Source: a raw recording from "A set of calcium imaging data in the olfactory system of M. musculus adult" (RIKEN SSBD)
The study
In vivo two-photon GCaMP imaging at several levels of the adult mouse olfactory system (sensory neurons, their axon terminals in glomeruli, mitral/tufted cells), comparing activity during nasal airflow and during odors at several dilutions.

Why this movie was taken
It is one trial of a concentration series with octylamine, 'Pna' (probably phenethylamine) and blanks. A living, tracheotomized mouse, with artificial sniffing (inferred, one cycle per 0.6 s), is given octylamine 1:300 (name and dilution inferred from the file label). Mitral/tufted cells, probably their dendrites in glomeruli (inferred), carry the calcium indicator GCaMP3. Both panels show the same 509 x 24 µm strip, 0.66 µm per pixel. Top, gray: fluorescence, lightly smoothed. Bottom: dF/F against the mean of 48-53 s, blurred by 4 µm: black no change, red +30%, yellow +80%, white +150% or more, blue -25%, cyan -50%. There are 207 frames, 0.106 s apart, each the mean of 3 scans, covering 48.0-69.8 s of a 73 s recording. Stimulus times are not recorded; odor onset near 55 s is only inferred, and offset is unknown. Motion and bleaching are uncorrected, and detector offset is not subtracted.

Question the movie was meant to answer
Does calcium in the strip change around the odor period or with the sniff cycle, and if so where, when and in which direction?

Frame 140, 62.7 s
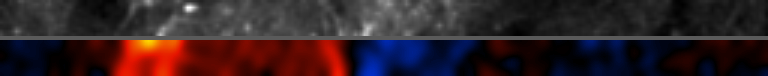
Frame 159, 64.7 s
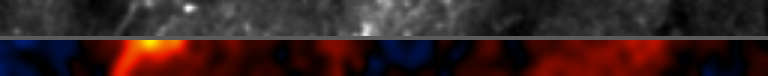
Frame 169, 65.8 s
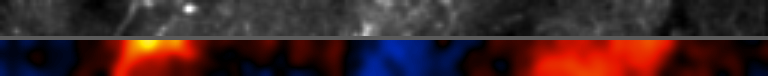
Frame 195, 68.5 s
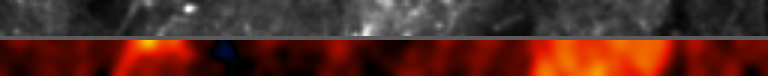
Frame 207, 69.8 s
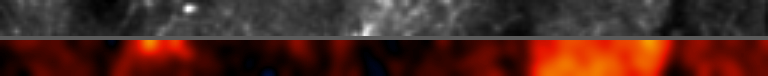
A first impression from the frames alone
A group silent during the probable odor period switches on about 1.5-2 s after it and holds a plateau to the end. Frames: this tissue is slightly low (about 4%) from onset to about 62.7 s, then ramps from about 63.0 s to about 50% and shows no recovery by 69.8 s, with sharp edges on both sides. Earlier measurements in these notes found no such rise in the blank or the 1:2700 trial. Established: off-responses and rebound from inhibition occur in mitral and tufted cells. Inference: the slow ramp over several sniffs and the plateau far above baseline look unlike a brief rebound. Alternatives include delayed sensory input from lingering amine, a nasal enzymatic product of octylamine, or sensory block that lifts as odor thins. Block is less likely because no brief onset response precedes the silence.

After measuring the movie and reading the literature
A quiet glomerulus brightened after odor, one trial
In the only trial available with strong octylamine, one patch of smell-relay dendrites dimmed slightly while the odor was probably on, then brightened by about half in the seconds after it probably ended, pulsing in the opposite half of the sniff cycle from before; the cause is untested.

This is one event in one trial. No second trial with octylamine 1:300, no valve or odor trace and no depth marker is available, so cause, repeatability and even the exact odor end are untested.

The strip crosses several patches of mitral/tufted dendrites, probably glomeruli. One patch, about 87 um wide between the central tuft and a dark gap, behaves as the first reader said. When neighbours light up at about 55.2 s it dims by about 5%, then climbs to +48% at 68 s and is +46% at the end. The rise is detectable at 63.0 s and half complete at 65.3 s, about 1.5 and 3.7 s after the odor's inferred end. It is a ramp more than a plateau. The patch moves less than half a pixel and brightens along its resting structure. The gray panel, decoded separately, shows the same course. In four of four other trials, processed identically, no place ends more than 10% above its pre-odor level. Averaging, blur or baseline choice is thus unlikely to have made it; the excerpt does hide recovery.

The patch also pulses differently. Measured cycle by cycle against the central tuft, none of 11 pre-odor cycles is inverted, but seven of seven are at 65.5-69.8 s. The far end, which also rises late, has five of seven. Three other regions, and the patch itself in four other trials, have none of seven. An unchanged rhythm on a ramp did not invert in 1000 simulations. Against a tidy story, only one of five cycles is inverted as the ramp starts, the far end inverts only near the end, and the patch shifts phase during octylamine 1:2700 too. A left streak I first counted failed its control and is dropped.

Two explanations stay close. A post-odor response of the bulb circuit (about 45%) fits published long-lasting responses in the same compartment that oppose the odor response (PMC13066794). Residual amine arriving late, with inhibition or sensory block lifting (about 35%), fits the restriction to the strongest octylamine and the inverted rhythm in two regions. The small suppression and the far end's late rise count against simple rebound; absence of excitation during strong odor counts against simple residue. A spontaneous event remains possible (about 10%).

What is left as new is narrow: a slow octylamine event seen at 1:300 and not at 1:2700, with inverted sniff rhythm. The source paper was not found. Repeats at 1:300 with odor and airflow traces, several durations, and imaging of sensory terminals would decide.

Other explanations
1. Lingering octylamine giving late sensory input, perhaps on the opposite airflow half-cycle, with block, antagonism or inhibition lifting as it thins: about 35%. FOR: only at the strongest octylamine; two separate regions (target 7 of 7, far end 5 of 7 cycles) take on the inverted rhythm. AGAINST: no excitation while odor was presumably strongest and no onset transient (-2% at 55 s); 1:2700 gives no clear excitation, its +4 to 8% being largest at the patch edges like scattered light. Untested: odor and airflow traces, terminal imaging.
2. Enzymatic product of octylamine: about 5%. Fits delay and dose; no direct evidence.
3. Axial motion, focus or brain state: about 5%. AGAINST: sharp borders, kept structure, stable tuft rhythm. Depth not measured.
4. Spontaneous event unrelated to odor: about 10%. AGAINST: no late bin above +10% in 4 of 4 other trials. FOR: one event, and only 48-69.8 s of each 73 s recording is seen, so the base rate is poorly known.

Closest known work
Nearest opened: PMC13066794 (passages). Same: M/T dendrites per glomerulus in mouse, two-photon calcium; distinct ON and OFF populations, anticorrelated, with odor information outlasting the odor. Differs: fixed concentrations (it lists concentration dependence as untested), PID-checked timing, and no inversion of sniff phase in the passages read. Left as new: one octylamine event seen at 1:300 and not at 1:2700, slow, with an inverted sniff rhythm.
PMC3578271 (passages): juxtaglomerular cell bodies with transient OFF responses that follow stimulus duration.
PMC11908152 (passages): M/T glomeruli with non-monotonic concentration responses and suppression growing with excitation; no late rise in the passages read.
PMC8059884 (passages): slow or prolonged glutamate input, starting during odor.
PMC6397952 (abstract only): M/T cells responding to concentration decreases.
PMC3626767 (abstract only): retronasal odor drives glomerular input.
No paper search was made specifically for sniff-phase inversion of OFF responses, so its novelty is unchecked.

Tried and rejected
Phase inversion in the left streak (columns 110-150), claimed in the first draft, is DROPPED: its rhythm is tiny and anticorrelated in 3 of 11 pre-odor cycles here and in 4 of 4 last cycles of Pna 1:300, 3 of 4 of Pna 1:8100.
Against a clean inversion: at 62.5-65.5 s, the first part of the ramp, only 1 of 5 target cycles is inverted; the far end is not inverted by fit at 65-67.4 s (+11 deg). The target in 1:2700 is anticorrelated in 7 of 9 odor cycles (fitted phase +109 to +114 deg), so a phase shift is not confined to the late event.
Detrending as cause of inversion: 0 of 1000 simulated traces.
Frame projection: each frame averages 3 scans (0.106 s), about 5.6 per sniff, enough for the rhythm and the slow rise; faster heartbeat could alias but would not invert only some regions (inference). The 4 um blur cannot make an 87 um patch; baseline choice cannot make a rise absent in four trials processed alike. The excerpt does hide recovery and 0-48 s.
Bleed from the far end: unlikely, a dark gap lies between and the far end was falling or flat. Match to Pna pattern (r = 0.44): uninformative, that trial is shifted 2.3 px. Weak 1:2700 excitation: not accepted. Checks stopped at a registration argument; rerun in a check.

